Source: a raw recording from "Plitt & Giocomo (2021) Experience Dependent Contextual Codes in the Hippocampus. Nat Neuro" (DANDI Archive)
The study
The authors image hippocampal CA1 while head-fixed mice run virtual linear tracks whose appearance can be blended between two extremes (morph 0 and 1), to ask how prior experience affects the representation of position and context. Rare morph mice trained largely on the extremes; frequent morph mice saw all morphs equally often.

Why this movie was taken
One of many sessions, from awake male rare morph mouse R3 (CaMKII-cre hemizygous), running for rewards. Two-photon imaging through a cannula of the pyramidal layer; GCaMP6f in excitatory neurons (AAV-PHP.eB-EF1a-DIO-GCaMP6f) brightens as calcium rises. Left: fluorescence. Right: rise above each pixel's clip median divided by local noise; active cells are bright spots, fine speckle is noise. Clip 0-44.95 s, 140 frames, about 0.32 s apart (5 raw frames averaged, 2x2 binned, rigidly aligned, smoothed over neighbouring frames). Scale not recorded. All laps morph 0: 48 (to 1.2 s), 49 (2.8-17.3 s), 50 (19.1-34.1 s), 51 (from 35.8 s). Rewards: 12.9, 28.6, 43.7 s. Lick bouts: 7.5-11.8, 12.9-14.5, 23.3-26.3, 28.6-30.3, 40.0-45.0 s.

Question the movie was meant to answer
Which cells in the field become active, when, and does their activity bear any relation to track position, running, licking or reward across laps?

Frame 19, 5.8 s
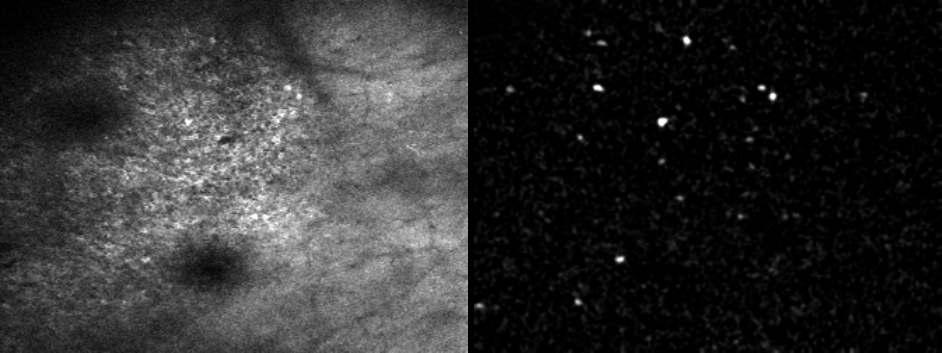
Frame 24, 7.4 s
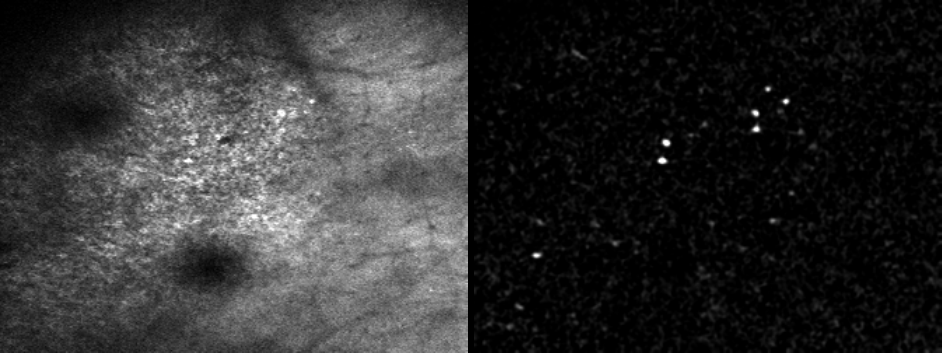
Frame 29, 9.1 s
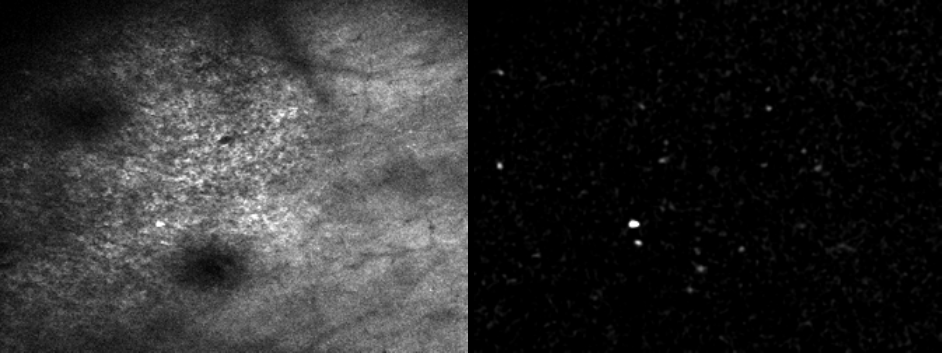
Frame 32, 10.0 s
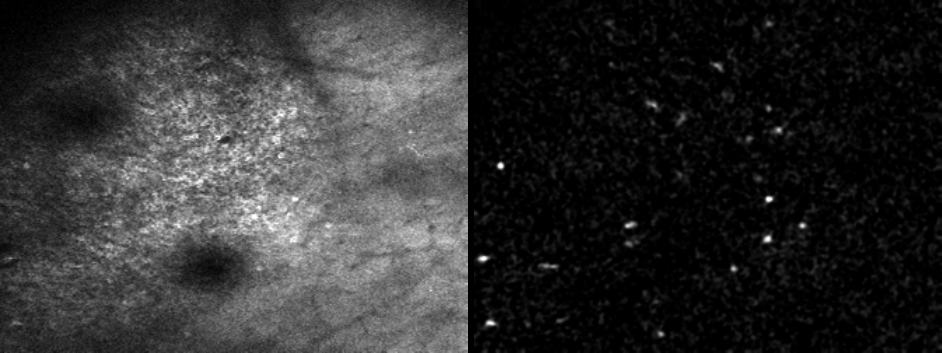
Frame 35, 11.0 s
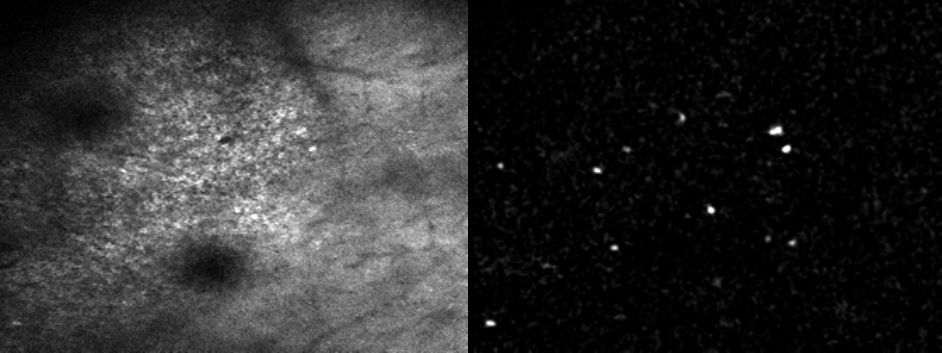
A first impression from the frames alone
The gap between laps has its own returning set of cells in all three gaps. Seen: in the gaps (1.3-3, 17.5-19.1 and 34.3-35.9 s) the same somata light up, including a mid-patch soma, one inside the neuropil edge and a close pair or trio at the patch margin. The 2.3, 17.8 and 34.6 s frames share at least three sites. There is no licking or reward, and the notes give fast running. Inference: the off-track interval is represented like a further track segment, or the cells code elapsed time, distance run or the expected lap start. The background does not mention such a code.

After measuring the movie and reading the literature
Same brain cells fire in order between laps
In each of three short gaps between laps, many of the same hippocampal cells of this mouse fired again in much the same order, as part of a sequence running from the end of one lap into the start of the next.

Between laps this mouse runs on at full speed for under two seconds, off the virtual track, without licking or reward. The first reader saw the same cells light up in all three such gaps. That holds, with limits.

The strictest test chose cells in one gap, requiring them to rise at least 0.2 s after the lap ended and peak before the next began, and looked for them in another. They were active in 37 of 56 cell-gap tests; the same cells were active in 3-9% of other windows, never above 22%. Cells peaking inside both gaps kept their order (rank correlations 0.87, 0.89 and 0.94, on 12, 6 and 6 cells). The whole population pattern agrees (0.40-0.50 between gaps, never above zero elsewhere), as does a test on raw pixels without choosing cells. Averaging and smoothing blur time by about 0.3 s but cannot make cells recur 16 s apart, and the image moves no more in gaps than elsewhere.

'Its own set' is only half right. Of 22 repeating spots, 11 are consistently confined to the gap, 3 lean on the end or start of the track and 8 are mixed. Only 4 pass the strict threshold in all three gaps, and 19 of the 56 tests were misses. One bright margin cell is weak in the third gap, and the close group returns with its members trading brightness. The match is part of a longer sequence, from about a second before lap end to three seconds into the next lap.

It is not general. A second session of this mouse and one other mouse, R1, pass the same test; F1, R5 and F2 do not clearly do so, making two of five mice.

The likeliest reading, about 0.75, is that CA1 here treats the gap as another stretch of the lap cycle. What moves the sequence along is untested: the gaps are alike in length and speed, the display is unknown, and unequal gaps in other mice gave no support. Ten of eleven short gaps cover roughly 88-114 cm of running, which hints at a fixed stretch but rests on two-second mean speeds.

The source paper could not be opened, so whether it reports this is unknown. The kind is known. Sosa, Plitt and Giocomo identified place cells in the between-lap period and found sequences reaching into it; Sun and colleagues found activity in a dark teleport joining one trial's end to the next start. Only the instance is new. A whole session with gaps of unequal length would be needed to find its cause.

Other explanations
1. Track-end or track-start fields plus calcium decay. The test is cells with onset at least 0.2 s after lap end and peak before lap start: 37/56 held-out hits, and 11 of 22 repeaters consistently in the gap. It does account for 3 of 22 and may contribute to the 8 mixed, and smoothing leaves about 0.3 s of doubt at the boundaries. About 0.1 as the whole explanation.

2. Movement, focus or running drive. Lateral shift and image match are equal in gaps and elsewhere; gap frames do not resemble fast early-lap frames (-0.07 to -0.12) but do resemble other gaps (0.43-0.45). Small axial shifts were not measured directly. About 0.03.

3. Chance. Against: held-out, population and ROI-free tests. Below 0.02.

4. Response to what is displayed at lap end or in the gap. Untested; about 0.25, overlapping the best explanation.

5. Pure time or pure distance code. Untested here.

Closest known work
Nearest opened: PMC12229899 (Sosa, Plitt & Giocomo 2025; passages). Same: same laboratory, CA1 two-photon imaging, 450 cm virtual track, a between-lap teleport period in which place cells were identified and into which reward-relative sequences extend sparsely. Differs: jittered grey display then a 50 cm grey tunnel, and moved rewards; track-relative density was highest at the track ends.

PMC11964937 (Sun et al. 2025; passages). Same: the CA1 population trajectory forms a ring closed by activity in the 2 s dark teleport between trials. Differs: two trial types, fixed 2 s, population trajectory.

PMC10712950 (time or distance coding on a treadmill; abstract in a check, not opened).

Left as new: only the instance, namely lap-to-lap recurrence and order of in-gap cells in this recording.

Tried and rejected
A random-triplet null wrongly admitted windows one lap apart; the corrected one has only 15-18 triplets and is not relied on. Slope fits for time against distance were too broad. F1 was first counted as a repeat on its population match; the held-out test does not support that. A first distance tally was miscounted and is corrected to 10 of 11 short gaps at 88-114 cm. Weak mid-track matching (about 0.05) may reflect positions known only every 2 s and variable slow running, so the gap is not claimed to be coded better than the track. Lower matches where neighbouring laps differ in morph (R3 501, R1) cannot be separated from session and image quality.

